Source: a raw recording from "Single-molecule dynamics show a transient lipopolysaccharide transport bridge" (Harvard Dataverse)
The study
The authors follow single dye-labelled subunits (LptA, B, C, D or E) of the machine that carries lipopolysaccharide from the inner to the outer membrane of bacteria (inferred to be live Escherichia coli), using TIRF, which lights only the cell side next to the coverslip.

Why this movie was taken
It is one of several recordings of labelled LptB, the machine's cytoplasmic ATPase, in cells induced with arabinose (concentration unknown) to make extra wild-type LptC; uninduced cells are the control. Yellow to white: LptB (tag and dye unknown). Blue: cell bodies from one inverted phase-contrast still taken about 22 s earlier and repeated in every frame, so it cannot show change and may be offset. 150 frames, 0.10 s apart, 0 to 15.2 s, the start of a 51 s recording; no stimulus is recorded during it. The view is a spot-rich 30.7 µm crop, 0.080 µm per pixel, lightly smoothed, background-subtracted, with fixed contrast and no bleach or drift correction. Spots can vanish by bleaching, blinking or leaving the lit zone; some may be dye on the glass. Brightness and spot counts cannot be compared between movies.

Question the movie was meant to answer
How do single LptB molecules behave over time when extra LptC is made?

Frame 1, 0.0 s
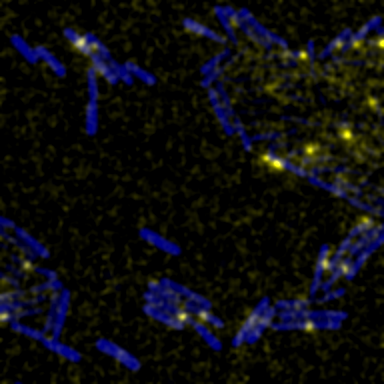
These are *E. coli* cells, growing singly and in packed microcolonies, and the subject is the machine that carries lipopolysaccharide to their surface. From other work, two LptB subunits sit on the cytoplasmic face of the inner membrane, clamped to LptF and LptG. Their ATP hydrolysis powers extraction of lipopolysaccharide, which passes to LptC and along a periplasmic LptA bridge to LptD/E in the outer membrane. A bridged LptB should therefore be nearly immobile, held through LptD/E. LptB in an unbridged inner-membrane complex should wander, and free cytoplasmic LptB should move too fast to form a sharp spot at this frame rate. Extra LptC could fill LptC-poor transporters and favour bridging, or compete for LptA and leave more LptB mobile; the experiment probes that balance.

At this first moment, labelled LptB appears as a few compact spots in the small clusters and large microcolony, while several cells show none, so only a sparse subset is detected. Compact spots suggest molecules that stayed nearly put during the exposure, probably at the membrane. The fainter haze in the crowded colony could be mobile or out-of-focus LptB, or autofluorescence. The bright pair at the colony's edge may include dye on glass. One frame cannot separate bridged from wandering LptB; persistence and displacement must do that.

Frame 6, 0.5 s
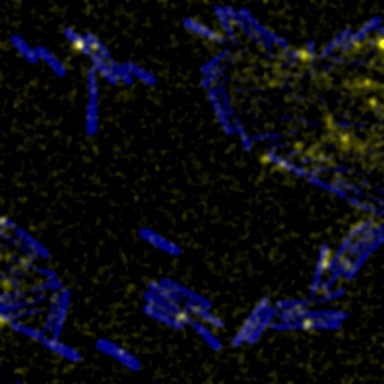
Labelled LptB already shows two behaviours: some molecules hold their place for half a second, while others are lost within a few frames. Near-stationary spots in the upper small cluster, the central microcolony and the large colony fit LptB held in bridged transporters, although very slow membrane wandering would look similar over so short a time.

The brighter of the pair at the large colony's edge stays bright to 0.4 s, shifting by 0.2–0.3 µm, then drops to faint signal by 0.5 s while its partner remains. So abrupt a loss fits bleaching, blinking or release of one or a few labelled molecules; dye on glass is still possible.

One spot inside the large colony instead shifts by roughly 0.3–0.4 µm as it dims, while its neighbours stay put, so stage drift is unlikely. This is probably LptB moving slowly in an unbridged inner-membrane complex, though one molecule fading beside another could mimic it. A nearby spot is lost after 0.1 s, and another, on the colony's left, is distinct only from 0.2 to 0.4 s. Those brief appearances could reflect LptB binding and leaving the membrane complex, but bleaching, blinking or faster diffusion explains them equally well. Nothing here yet isolates an effect of extra LptC.

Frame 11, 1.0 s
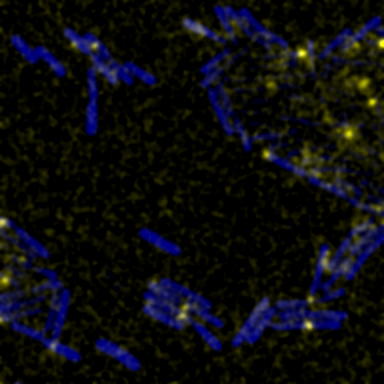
Some LptB molecules remain confined for a full second, strengthening the case for a slow, membrane-held population. Spots in the lower-right cluster and the right of the large colony keep their places, despite flicker. This fits transporters held by a bridge, but one second cannot exclude slow unbridged complexes.

Another LptB lower in that colony shifts stepwise by about 0.4–0.5 µm while fixed neighbours stay put, probably an inner-membrane complex wandering. On the colony's left, the spot seen at 0.2–0.4 s comes back within about 0.2 µm of the same place by 0.7 s and fades again by 1.0 s. One held LptB that blinks is the simplest reading, though repeated brief capture at one site would look the same.

One of the upper-cluster spots earlier counted as near-stationary smears and fades, so half a second of stillness did not establish stable bridging; its neighbour about 1.4 µm away keeps its place. At the large colony's lower-left tip, a spot disappears for about 0.2 s and returns nearby: the same LptB blinking or re-entering the lit zone, or a second one. Disappearance therefore cannot be equated with unbinding.

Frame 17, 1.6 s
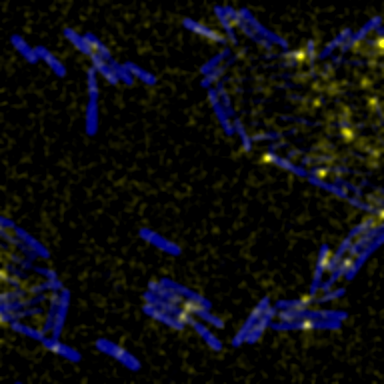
Flicker in one place now looks like the main behaviour of the slower LptB, so fading is a poor guide to when a molecule leaves its complex. Two long-lived molecules inside the large colony stay within about 0.4 µm, one of them far more tightly, while a third nearby brightens at 1.3–1.4 s and then dims without moving away. On the colony's lower edge, another emerges by 1.1 s, nearly vanishes at 1.4 s and is sharp again at 1.6 s about 0.4 µm farther along the edge. Blinking of a membrane-held LptB that also moves a little would explain this; a second molecule replacing it is about as likely.

The molecule on the colony's left sharpens a third time in the same place at 1.2 s before being lost, which favours one held, blinking LptB there. In the lower-right cluster a new LptB appears at 1.1 s and holds to 1.6 s.

In an isolated cell beside the colony, LptB signal instead spreads along the body, probably mobile molecules. Confinement fits bridged transporters but does not yet prove bridging.

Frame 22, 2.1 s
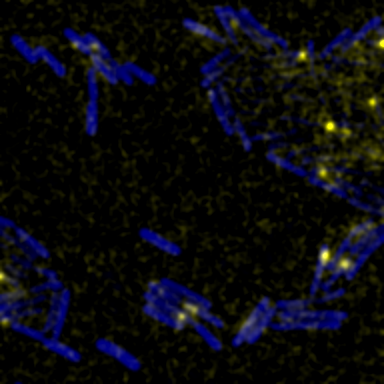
Membrane-held LptB is best shown now by molecules in the large colony that stay in place while their brightness changes. One keeps its position to within about 0.1 µm from 1.6 to 2.1 s. A neighbour is as steady while it dims, which suggests dye loss or blinking rather than drifting away. This tight confinement fits a bridged transporter, but half a second is still short.

A new molecule emerges beside it at 1.8 s, over 1 µm away, and is sharp by 1.9 s. It stays within about 0.4 µm, so it is probably newly slowed, newly lit or unblinked LptB, not the neighbour hopping. Another appears at 1.7 s, holds still and is lost by 2.1 s.

At the colony's lower-left tip, the compact signal gives way at 1.9 s to faint signal along the cell end, then vanishes. LptB may have been released to diffuse, though bleaching over mobile background looks the same. The lower-edge molecule dims at 2.0 s and partly recovers in place, again favouring blinking.

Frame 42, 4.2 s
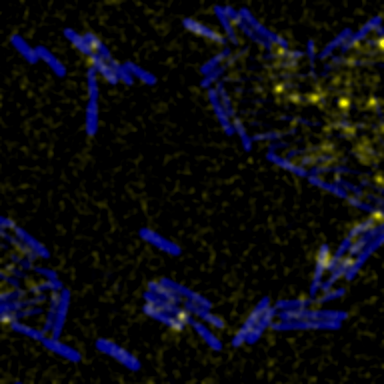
LptB now separates more clearly into confined and wandering molecules, and one molecule appears to switch between the two. On the right of the large colony, one LptB stays within about 0.1–0.2 µm for the full 2.1 s, the tight hold expected of a bridged transporter, though dye on glass would be as still. Near that colony's upper edge, an LptB that had kept its place since the start begins to slide from about 2.3 s and moves about 1.7 µm the same way in successive steps, fading and returning en route, while its neighbours stay put. This is probably an inner-membrane complex that has become free to wander, so two seconds of stillness did not mean a lasting bridge; a single such track does not establish directed transport.

Two molecules emerge by 2.5–2.9 s and then shift by up to about 0.6 µm; another appears at 3.5 s and stays within about 0.4 µm. They may be newly captured LptB, but unblinking fits equally well.

The lower-edge molecule brightens again at 2.4 s but is missing from 2.7 s, so blinking alone no longer explains it well; bleaching or departure is likelier. In the lower-right pair the right-hand molecule holds to 3.9 s and then dims in place, while the bright left-hand one creeps about 0.5 µm before fading. Confined and mobile LptB coexist here, but extra LptC's effect remains unresolved without the control.

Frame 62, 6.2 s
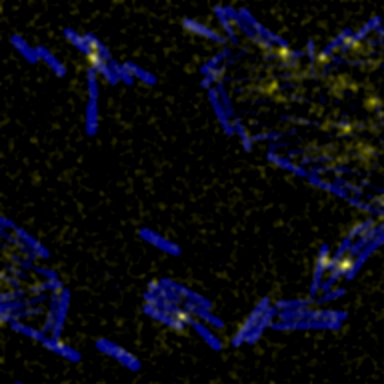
The brightest LptB signal here is lost abruptly while several other molecules stay confined for at least two seconds. In the upper right of the large colony, a spot that had been bright and still since the start vanishes between 4.7 and 4.8 s without dimming first or drifting away. A single bleaching dye fits best, though sudden release into fast diffusion would look the same and the clipped brightness could hide an earlier partial loss.

On the right of the same colony, one molecule remains within about 0.1 µm throughout, though it dims late. This fits a bridged transporter, although dye on glass remains possible. A central-microcolony molecule also holds, and the right-hand molecule of the lower-right pair, bright again by 4.6 s after dimming, stays within about 0.5 µm, so it had probably not left the membrane.

Two LptB signals in the upper part of the large colony disappear around 4.9 s and are sharp again by 5.5 s, one within about 0.2 µm, the other about 0.6 µm from where it stood at 4.2 s. Blinking explains the first best; the second could also be slow wandering or replacement.

Nearby, another LptB shifts by about 0.5 µm over a second before fading, probably within an unbridged complex. One lower in that colony, lost at about 4.0 s, is back close to the same place by 4.8 s, stays within about 0.5 µm and dims by 6.2 s: dye recovery of a held molecule, or a second LptB captured there.

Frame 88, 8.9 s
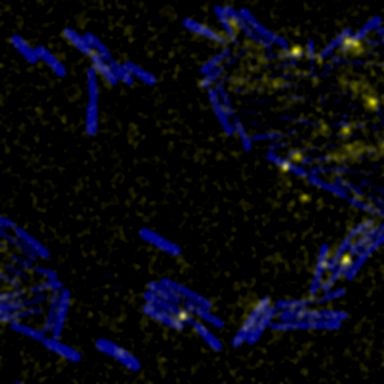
LptB now shows a range of dwell times, and one spot shows the limit of using stillness as evidence for bridging. A new LptB emerges on the lower edge of the large colony at 6.4–6.6 s, near where the brighter tip spot was lost at 0.5 s, and from 7.1 s stays within about 0.2 µm, while the molecule on the colony's right holds its place throughout. Both fit bridged transporters. In the left-hand microcolony another LptB appears, stays confined for about 1.3 s and is lost without visible drift; brief capture, bleaching and blinking all remain possible. One farther along the large colony's lower edge instead slides about 0.5 µm in its first 0.3 s and then slows, ending about 0.9 µm from where it began by 8.2 s, so a mobile LptB may have been caught there. In the upper small cluster, a molecule held within about 0.1–0.2 µm since the start is lost at about 6.6 s.

By 8.0 s a spot also appears over 1 µm outside the colony and stays within about 0.1 µm to 8.9 s. It is probably stray dye or protein on the glass, so late arrival and tight confinement are not unique to transporters.

At the upper edge, LptB dims, is faintly traceable in between, and is sharp again about 1 µm away by 8.9 s, which favours slow wandering over replacement. The right-hand molecule of the lower-right pair is lost for about 0.8 s, then returns within about 0.4 µm, favouring blinking.

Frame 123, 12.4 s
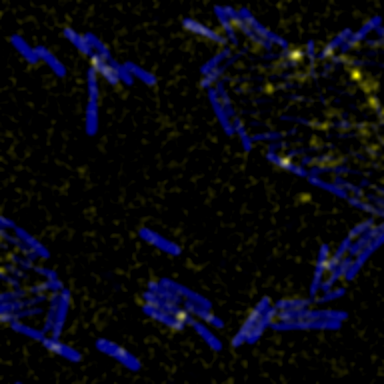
Two LptB molecules now stand out for how long they are held: one on the right of the large colony and one in the central microcolony keep their places within about 0.1–0.2 µm for another 3.5 s. That is the behaviour expected of bridged transporters, but the probable stray spot outside the colony is just as still.

Other LptB is held more briefly. On the colony's lower edge, the molecule present at 8.9 s shifts by about 0.5 µm near 9.1 s, flickers and is lost by 10.4 s, so its earlier stillness was not permanent. Farther along that edge two LptB molecules about 1.3 µm apart are sharp from 9.2 to 10.2 s, each within about 0.3 µm; one then shifts by roughly 0.5 µm and dims while the other fades nearly in place. Between these sites, another emerges at 11.1 s, shifts by no more than about 0.5 µm, and is lost by 12.4 s. The signal then seen about 2.9 µm away is probably a different molecule, close to where the first one had been held. Another appears near the upper right by 10.8 s and stays within 0.4 µm.

The upper-edge LptB holds until 10.2 s, hops about 0.5 µm, blurs into haze at 10.8 s and sharpens by 11.1 s, suggesting a spell of mobility, though defocus or replacement is possible. In the left-hand microcolony, a dim LptB probably creeps up to 1 µm along its cell, as an unbridged complex could.

The right-hand molecule of the lower-right pair is absent from 10.3 s, so bleaching or departure is now likelier than blinking.

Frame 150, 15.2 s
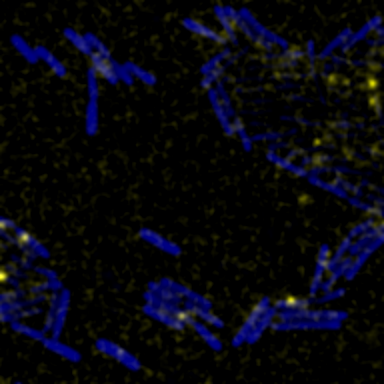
The longest-held LptB stays anchored as nearby LptB comes and goes, so confined and mobile populations coexist to the end. The molecules on the right of the large colony and in the central microcolony keep within about 0.1–0.2 µm for another 2.8 s, as bridged transporters should, but the probable stray spot outside does too.

Beside the right-hand one, a bright LptB lies about 1.2 µm away by 12.6 s. It brightens while the earlier upper-right molecule is still visible and fading about 1 µm away, so it is most likely a second LptB rather than the first having moved. It stays within about 0.3 µm to 14.7 s, then shifts about 0.4 µm. Two seconds of stillness therefore need not mean a lasting bridge.

The lower-edge LptB holds place until 13.4 s and is gone by 13.9 s, favouring bleaching or abrupt release over slow drift. Deeper in that colony, a dim LptB sharpens strongly at 14.3 s, holds to 15.1 s and weakens. New LptB appears in the lower-right cluster by 12.9 s and the left-hand microcolony by 14.3 s, both staying confined: capture or dye recovery.

The haze in the large colony is now about half as bright as at the start, so bleaching is shortening apparent lifetimes everywhere. Whether extra LptC shifts the balance needs dwell times and displacements from many molecules, compared with uninduced cells.

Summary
The *E. coli* lipopolysaccharide transporter starts with LptB, whose ATP hydrolysis powers lipopolysaccharide extraction. LptB should be nearly immobile when its complex is bridged to the outer membrane and wander when it is not; in other envelope machines, inner-membrane proteins do become confined when linked to outer-membrane partners (PMC5852019). Only a sparse subset of labelled LptB is visible, and it behaves in several ways. Two molecules, on the right of the large colony and in the central microcolony, are present from 0 to 15.2 s within about 0.1–0.2 µm, apart from flicker. Another in the upper small cluster is held as tightly until 6.6 s. Others are confined for one to a few seconds and then lost, including the lower-edge molecule last held at 13.4 s. At the upper edge, an LptB held for about two seconds then apparently moves about 1.7 µm by 4.2 s, probably an unbridged complex, and is held again afterwards. Faint signal along some cells is probably faster LptB or autofluorescence. New spots appear until the end, through capture, dye recovery or entry into the lit zone; some return to sites occupied before. The one shared change is loss of signal: the large colony's haze falls by about half and bright spots drop from about 12 to 7 per frame within the first 5 s. That is most simply bleaching, and no coordinated change in LptB's mobility stands out above it.

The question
The movie answers this partly. With extra LptC made, single LptB molecules are mixed: some are confined throughout (0.0, 1.0, 4.2, 8.9 and 15.2 s), others probably wander (2.3–4.2 s), and many are seen briefly. Bridged transporters therefore probably persist, and extra LptC has not mobilised every detectable LptB. Two uninduced recordings also contain both long-held and wandering LptB, and the share of tightly held tracks differs between them as much as from this movie, so the mixture is not by itself an effect of LptC. Confinement is not proof of bridging, because a spot outside the colony is equally still from about 8 s and is probably stray dye, and because one LptB apparently moved off after two still seconds. Lifetimes mix unbinding with bleaching and blinking. The movie cannot show whether extra LptC raises or lowers the bridged fraction; that needs many tracks from many induced and uninduced cells.

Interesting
1. One bright molecule in the colony's upper right vanishes between 4.7 and 4.8 s and does not return at that site (kymograph). This suggests a single dye bleaching, so perhaps one labelled LptB of the pair. I am fairly sure of the sudden loss but less of its cause, since its brightness is clipped throughout and could hide an earlier step. Counting steps in raw intensities at several laser powers would test it.

2. Two LptB molecules seem held for at least 15 s, so LptB may stay in one transporter through repeated ATPase cycles, although the cycling rate in cells is not measured here. I am moderately sure of the persistence but not of the bridging. Time-lapse imaging with dark gaps, with and without LptD depletion, would test it.

3. An isolated cell beside the large colony carries signal along its body throughout, while another lone cell stays dark. The lit cell weakens by roughly a third, no more than the colony haze, so bleaching explains its decline and only the difference between cells needs explaining. Labelling or LptB levels may vary; uneven LptC induction, known for the arabinose system at low inducer (PMC3935871), is my guess. Confidence is low. An LptC reporter and unlabelled cells would test it.

